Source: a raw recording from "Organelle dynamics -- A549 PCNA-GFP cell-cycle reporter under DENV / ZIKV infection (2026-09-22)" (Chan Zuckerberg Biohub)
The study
A549 human lung adenocarcinoma cells, endogenously tagged with PCNA-GFP (a reporter of DNA replication foci in S phase), were left uninfected or infected with Dengue or Zika virus at MOI 5, seeded at 70,000 cells per well, and filmed live in 3D on the mantis label-free and light-sheet microscope. Each condition has 28 fields in one well.

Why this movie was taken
It is one field of the Dengue well (C3) in a collection that follows the cell-cycle reporter with and without infection; it was not chosen for what it shows and may be uneventful. Left panel: PCNA fluorescence (white), an archive projection that may not span the cells' whole depth, reduced in size, gamma 0.55, fixed contrast; the brightest parts can saturate. Right panel: label-free phase of the same field, one plane. No channel reports which cells are infected. 91 frames, 30 min apart, from 3 h to 48 h after infection, so virus was added before the first frame. 0.227 µm per pixel. Bleaching, drift and focus are uncorrected. Fields of one well can overlap.

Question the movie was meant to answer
In a culture given Dengue virus, how do PCNA signal, cell division, and cell shape and survival change over time, if at all?

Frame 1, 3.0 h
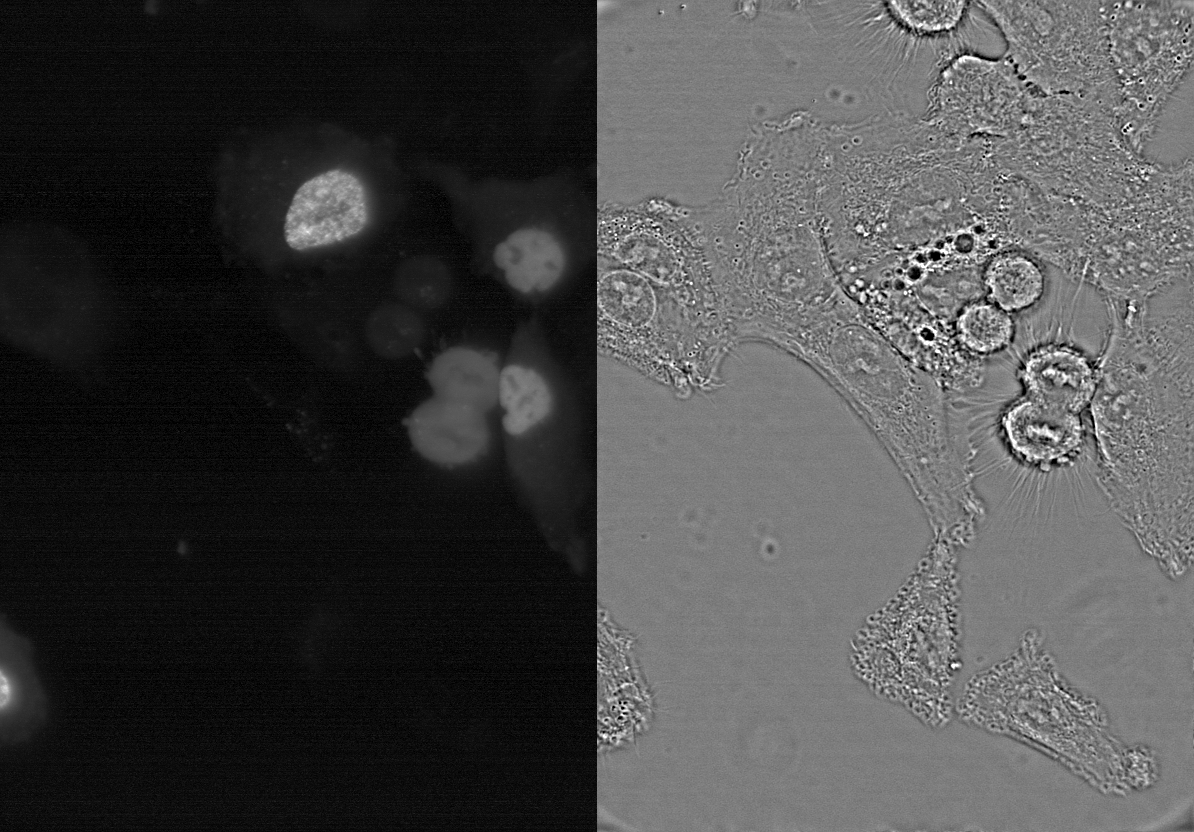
These A549 lung carcinoma cells carry GFP on PCNA, the sliding clamp that holds polymerases on DNA. In S phase PCNA loads at replication sites and forms foci; in G1 and G2 it is mostly diffuse in the nucleus, and at mitosis it spills through the cell when the envelope breaks down. Dengue virus, in contrast, copies its RNA on remodelled ER membranes in the cytoplasm, so the experiment asks whether infection disturbs the host's cycle or survival indirectly. At 3 h, entry and first translation are probably under way, and nothing here shows which cells are infected.

The culture is sparse and actively cycling. One nucleus is replicating, with bright, densely granular PCNA across it. Two others hold smoother PCNA that spares the nucleoli, fitting G1 or G2. Beside them a cell is in late anaphase or telophase: two joined, rounded daughters, each with a chromatin bar, are anchored by retraction fibres, and PCNA fills their cytoplasm. Many spread cells have almost no signal, so the reporter level varies widely and a dark nucleus cannot be staged. A neighbouring cell is full of vacuoles or droplets, next to two small, dim round cells, possibly recent daughters or stressed cells; this early, Dengue is an unlikely cause.

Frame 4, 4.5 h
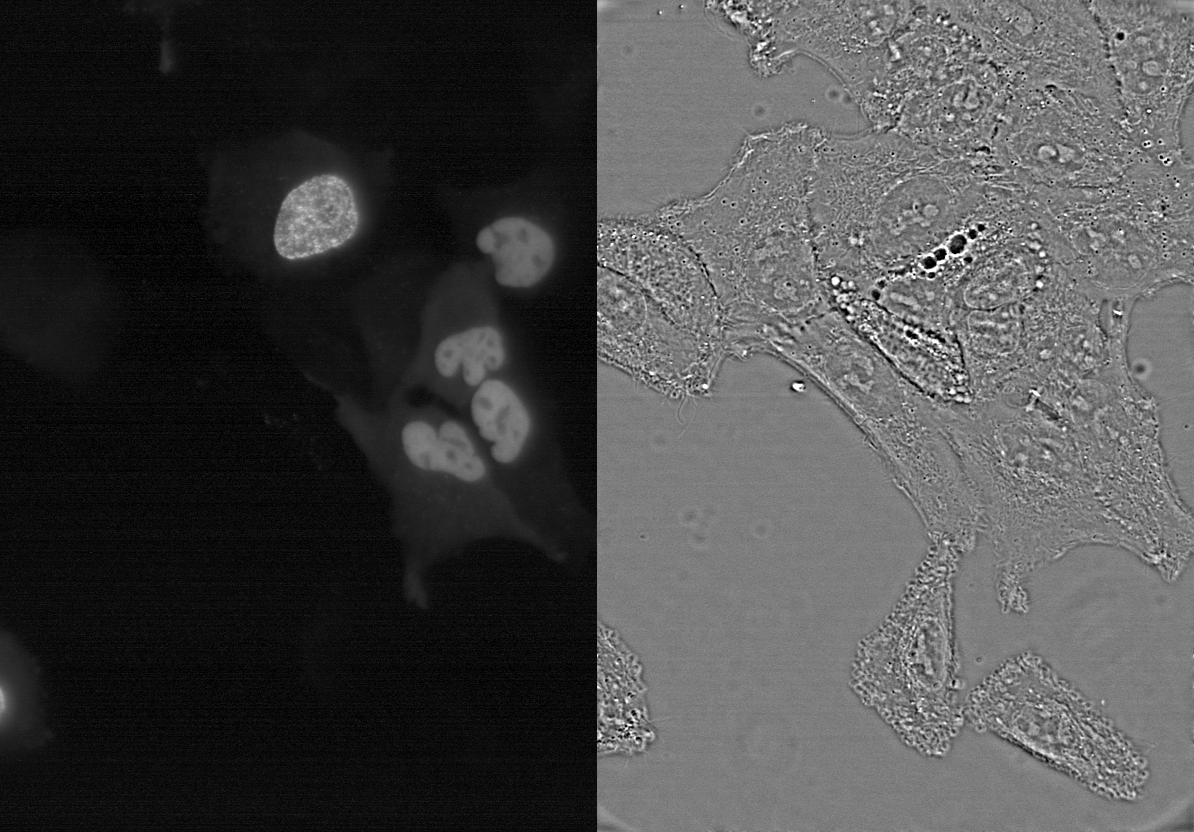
The dividing cell has completed mitosis, and both daughters have entered G1. By 3.5 h they had already flattened and rebuilt nuclei that concentrate PCNA, showing that the envelopes had resealed and import had resumed. By 4.5 h the cytoplasm is dimmer relative to the nuclei, and dark nucleolar gaps stand out. The smooth PCNA means no visible replication foci. Both nuclei re-formed fairly compact at 3.5 h and became deeply lobed by 4.0 h as the cells spread, which points to spreading forces more than to uneven envelope re-formation; the older neighbour is indented too, so this need not reflect infection.

The replicating nucleus stays in S phase, but its PCNA has shifted from coarse granules to a finer mesh with a brighter nuclear rim, perhaps as replication moves toward later-firing peripheral chromatin.

The two small round cells also flattened by 3.5 h and now show clear nuclei, which favours recent daughters over stressed cells. The vacuolated neighbour persists, its droplets now lined along its edges. No death is evident, and division and respreading proceed despite virus exposure.

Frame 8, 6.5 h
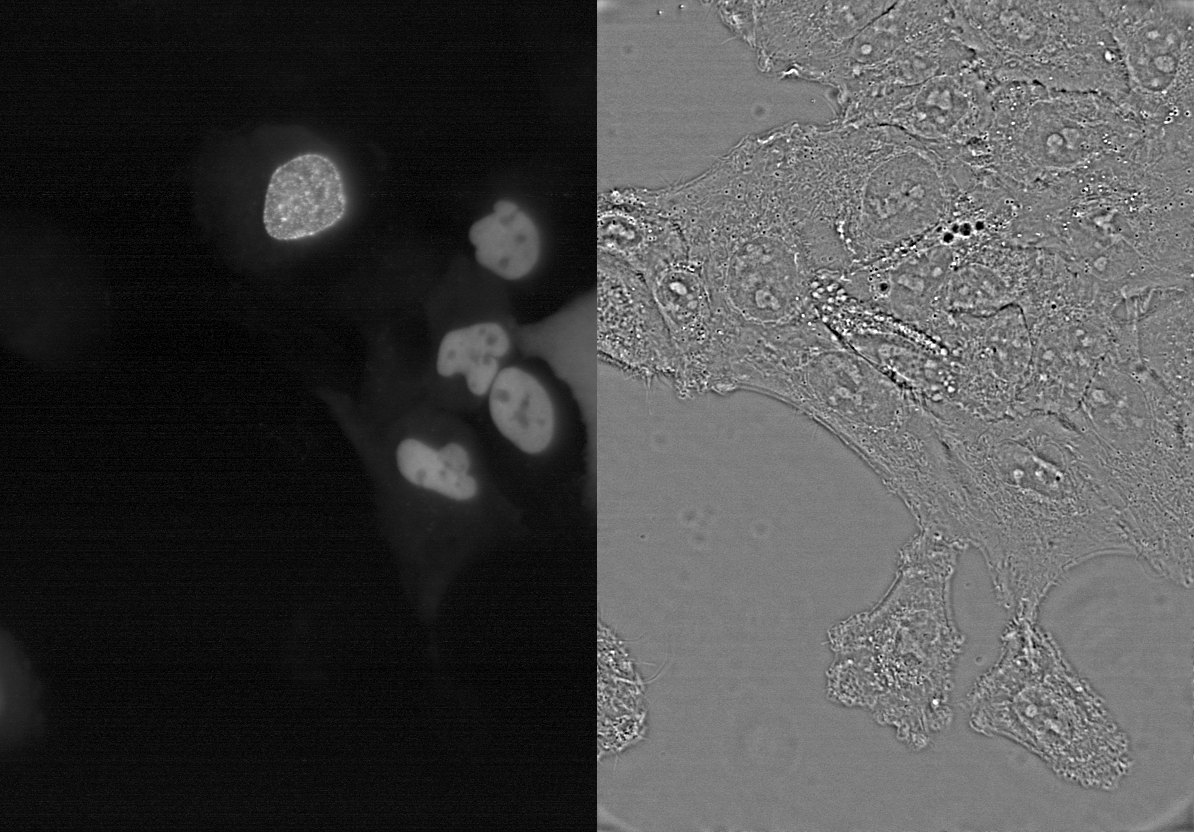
The replicating cell is still in S phase at 6.5 h: PCNA keeps its bright nuclear rim and scattered interior foci. The persistent rim is compatible with the proposed move toward peripheral, later-firing chromatin, but one projection cannot confirm it. The other labelled nuclei stay smooth, so no new S-phase entry is visible.

One nucleus in the cluster of three rounded into an oval by 5.5 h while its neighbours stayed lobed. Its lobing was therefore reversible, which favours a mechanical or post-mitotic origin over lasting damage.

A PCNA-dark cell at the far edge of the sheet probably divided: it became compact and high in contrast at 5.0 h, and two small nuclei occupied its place from 5.5 h. Across the cluster, a cell with strong cytoplasmic PCNA entered with a blebbed margin at 6.0 h, then spread a smooth edge by 6.5 h. It may be leaving mitosis, but its nucleus is out of view. No death is evident.

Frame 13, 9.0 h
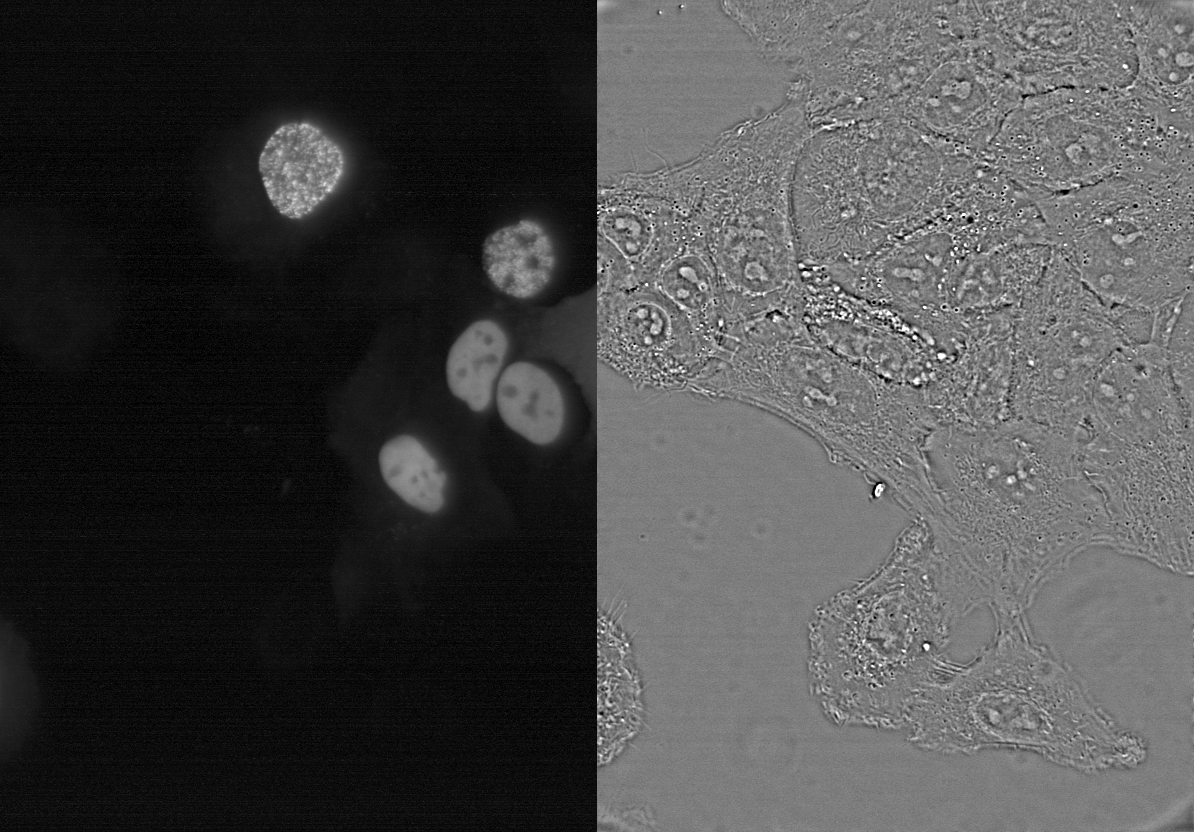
A second cell has entered S phase. The nucleus just outside the cluster of three kept smooth PCNA through 7.5 h, then filled with fine foci by 8.0 h that were brighter and coarser by 9.0 h, its nucleoli staying dark. PCNA has probably loaded onto early-firing origins across its euchromatin, so it was in G1, not G2; exposure to virus did not block this G1/S step. The first replicating nucleus remains in S phase, its interior foci larger and more distinct and its rim still marked, consistent with progress toward mid or late S.

In the cluster, PCNA stays smooth while both lobed nuclei lose their lobes, further support for reversible shaping.

At the far edge of the sheet, another PCNA-dark cell rounded at 7.0 h with a bar like a metaphase plate, then respread, leaving an additional nucleus: probably a division. Cytoplasmic PCNA in the cell beside the cluster dims slowly, fitting either post-mitotic import or thinning. Two peripheral cells touch and join their margins. No death is evident.

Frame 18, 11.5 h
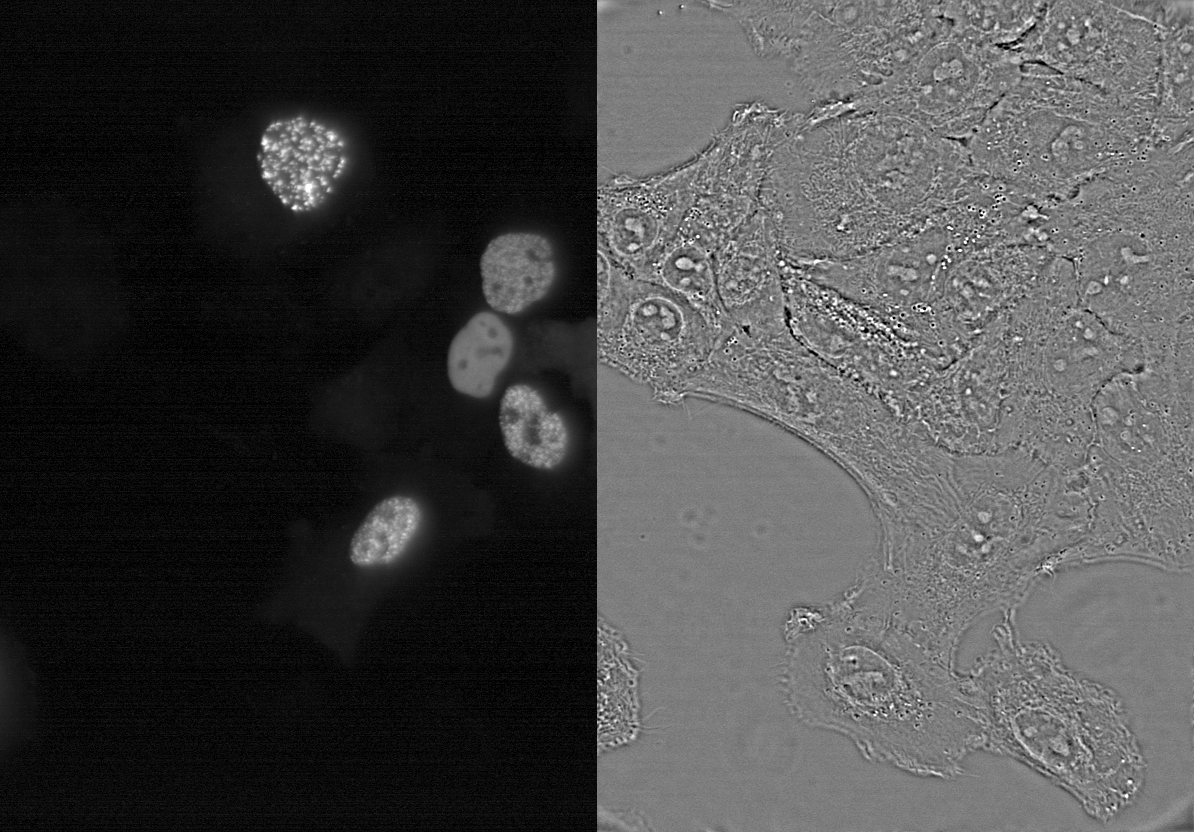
Two nuclei of the cluster now enter S phase one after the other. The older cell, nearest the cell with cytoplasmic PCNA, fills with foci by 10.5 h. The lower daughter of the 3 h division, in the cell stretching toward the peripheral pair, follows by 11.5 h, while her sister stays smooth. This daughter has therefore passed through G1 in about 8 h and loaded PCNA onto what are probably early origins, so virus exposure has not stopped that step.

The first replicating nucleus resolves its PCNA into fewer, larger, brighter foci, strengthening the case for mid-to-late S as heterochromatin replicates; its S phase exceeds 8 h. The second's coarse foci soften into a dimmer mesh as its nucleus enlarges, echoing the first's earlier transition.

Two PCNA-dark cells round up, at 9.5 h at the upper border of the sheet and at 11.0 h beside the vacuolated cell, then respread within 30 min. Both were probably in mitosis, though daughter pairs are not clearly resolved. No death is evident.

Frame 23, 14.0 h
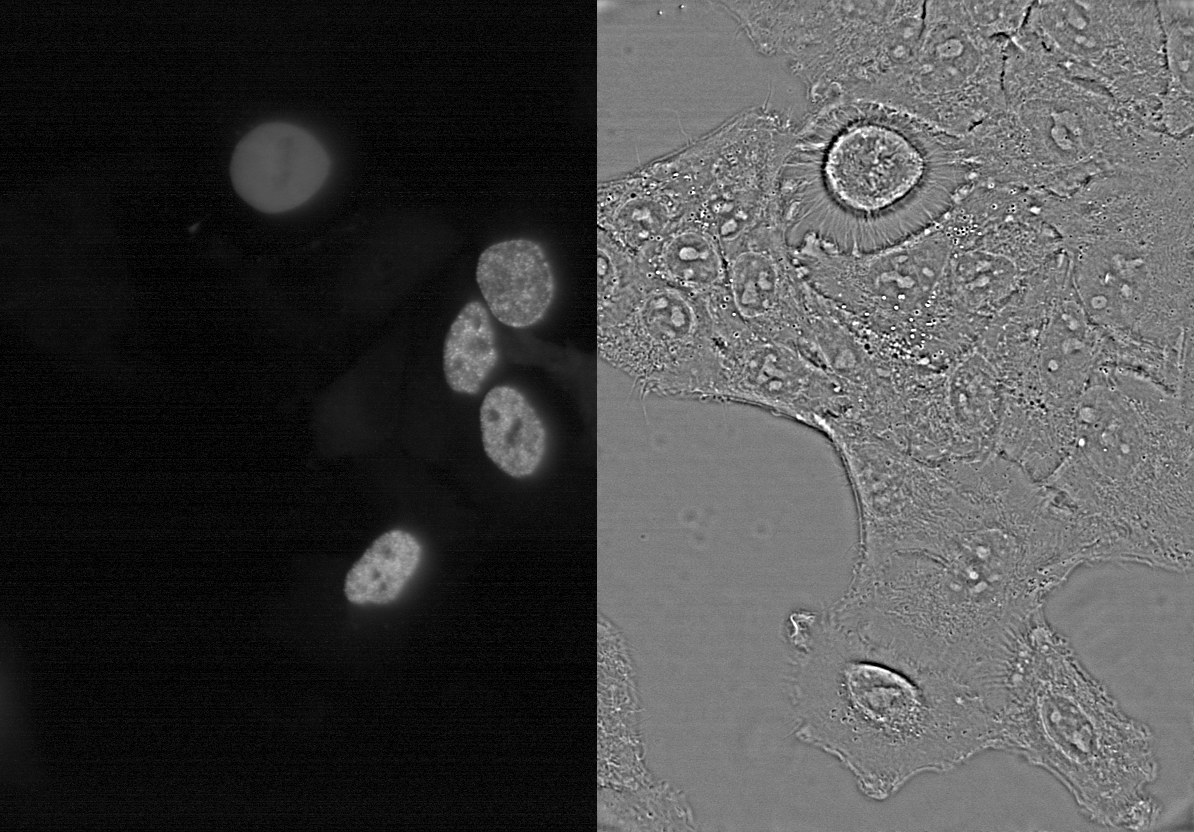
The first replicating cell finishes S phase, passes through G2 and enters mitosis. At 12.0 h it still carries fewer, larger foci, confirming late S. By 12.5 h they are gone and smooth PCNA spares the nucleoli: the clamps have unloaded as synthesis ends. The nucleus stays smooth through 13.5 h. By 14.0 h the cell has rounded up on radiating retraction fibres, with dimmer PCNA filling it and a faint darker central band, probably condensed chromosomes. Envelope breakdown has diluted PCNA into the cytoplasm. S thus lasted at least 9 h and visible G2 only 1–2 h, with no sign of a G2 block.

The last smooth nucleus of the cluster, the upper daughter of the 3 h division, fills with foci at 14.0 h. Both of these daughters have therefore re-entered S, about 8 and 11 h after they separated. The two earlier entrants soften to a finer mesh.

A PCNA-dark cell on the free edge contracts at 12.5 h and respreads by 13.0 h, perhaps dividing. One peripheral cell thickens around its nucleus but keeps nucleoli, so is probably still in interphase. No death is evident.

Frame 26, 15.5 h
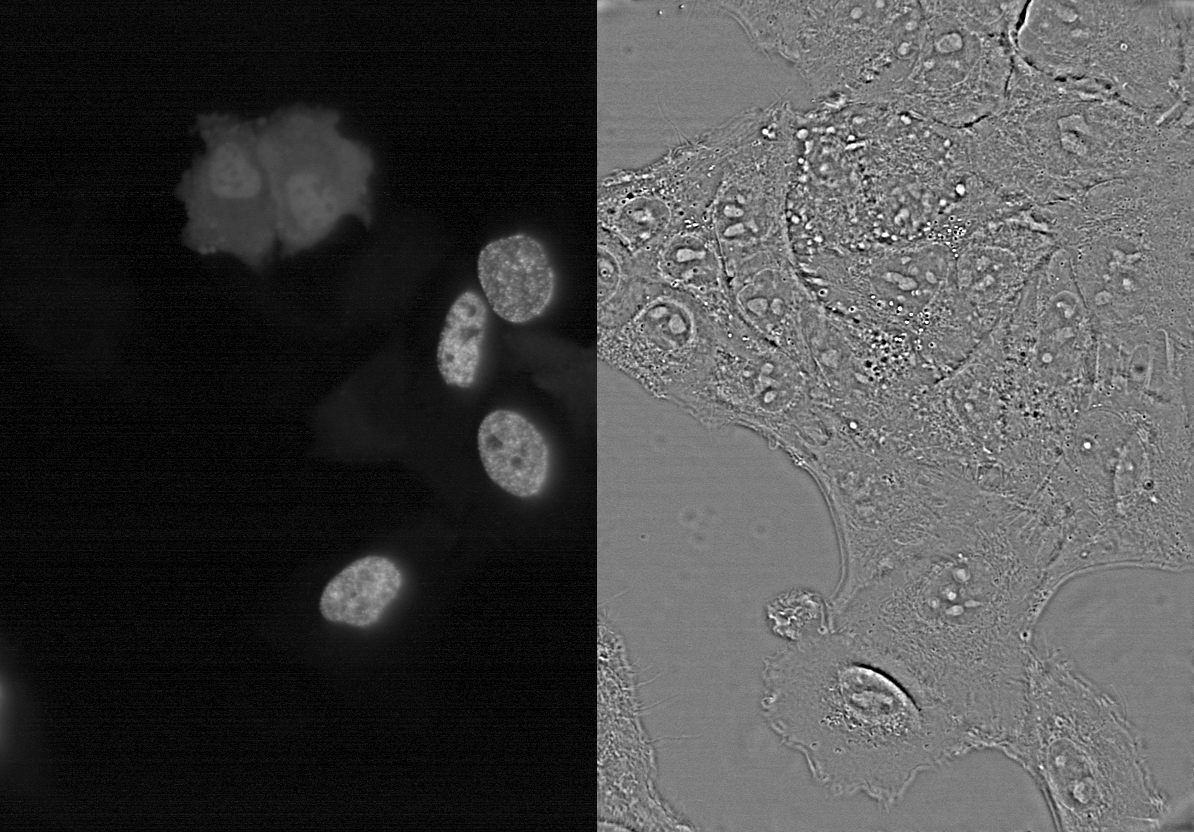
The first replicating cell completes mitosis: two daughters now share the footprint their mother held. At 14.5 h they pinch apart along a cleavage furrow with strong blebbing, as cortical contraction squeezes cytoplasm at the poles. By 15.0 h they have flattened, probably back along the old retraction fibres. By 15.5 h PCNA concentrates in rebuilding nuclei, more clearly in one daughter, but much remains cytoplasmic, so import is incomplete. Bright vacuoles or droplets line the new daughters' margins, as in the early vacuolated cell; this suggests that such vacuoles can accompany respreading and need not signal infection.

The nucleus that entered S at 8.0 h gains a sharp rim and more distinct foci over a dimmer interior, repeating the first cell's progression at about 7.5 h into S. The latest entrant keeps coarse, bright early-type foci, and the other two a finer mesh. One peripheral cell broadens its lamella, with a ruffled body at its edge, perhaps a folded protrusion. No death is evident.

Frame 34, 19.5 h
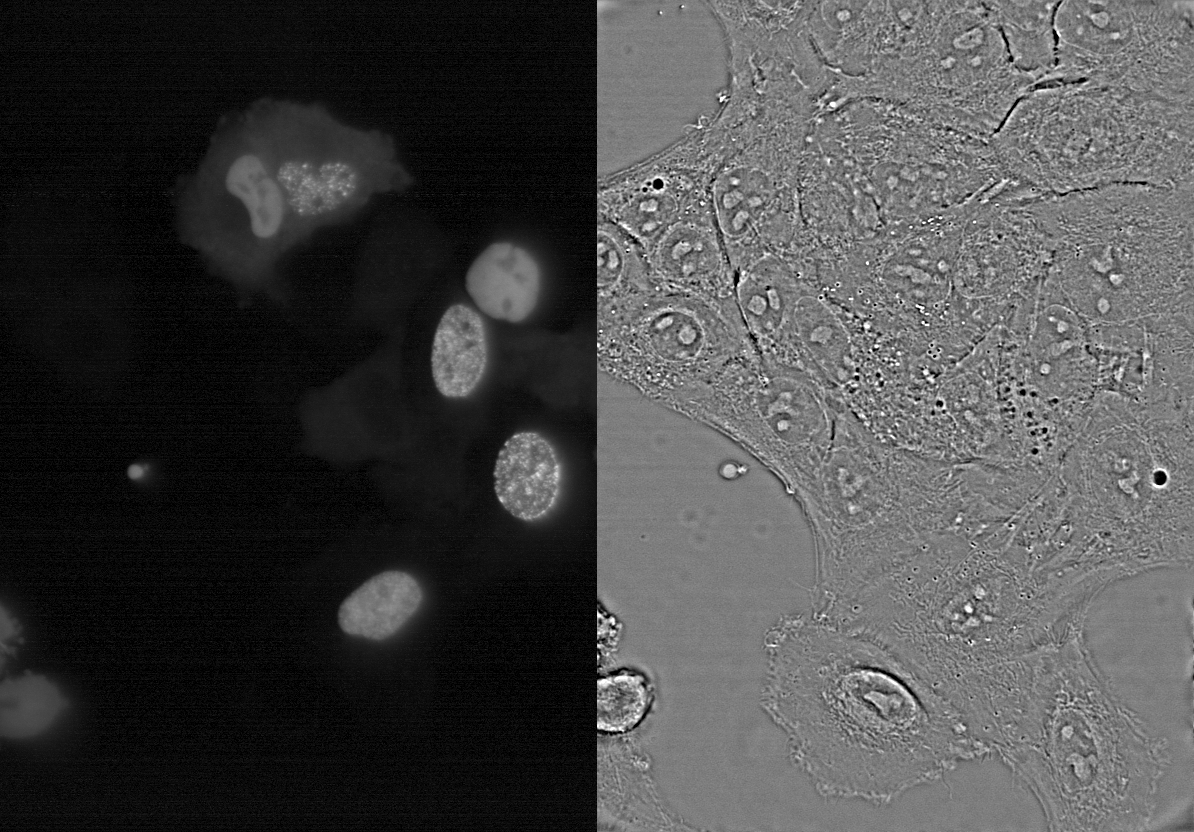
The second S-phase cell, which began replicating at 8.0 h, finishes DNA synthesis and enters G2. Its PCNA gathers into fewer, larger, brighter foci by 17.5 h. Only a handful remain at 18.0 h over a brightening diffuse pool, and by 18.5 h PCNA is smooth as the last clamps unload. S lasted about 10.5 h, so exposure to virus has not visibly stalled it. The older cluster nucleus follows, gaining a bright rim and coarser foci.

The lower daughter of the 3 h division behaves differently. Its foci fade from about 16.5 h into faint grain by 19.5 h, roughly 8 h after S entry, without first gathering into few large ones. Its replication may be slowing or ending early, although a shift in focus could soften the pattern.

One daughter of the 14 h mitosis fills with discrete foci at 19.5 h, entering S after only about 5 h of G1. Its sister stays smooth and bent. This asynchrony favours separate cells, although their PCNA-filled cytoplasms look continuous. Their vacuoles largely clear.

At the opposite free edge, a PCNA-bright cell loses its nuclear boundary and retracts by 19.0 h, and two rounded bodies replace it at 19.5 h: a probable division. A small PCNA-positive fragment in the cell-free gap has no visible source.

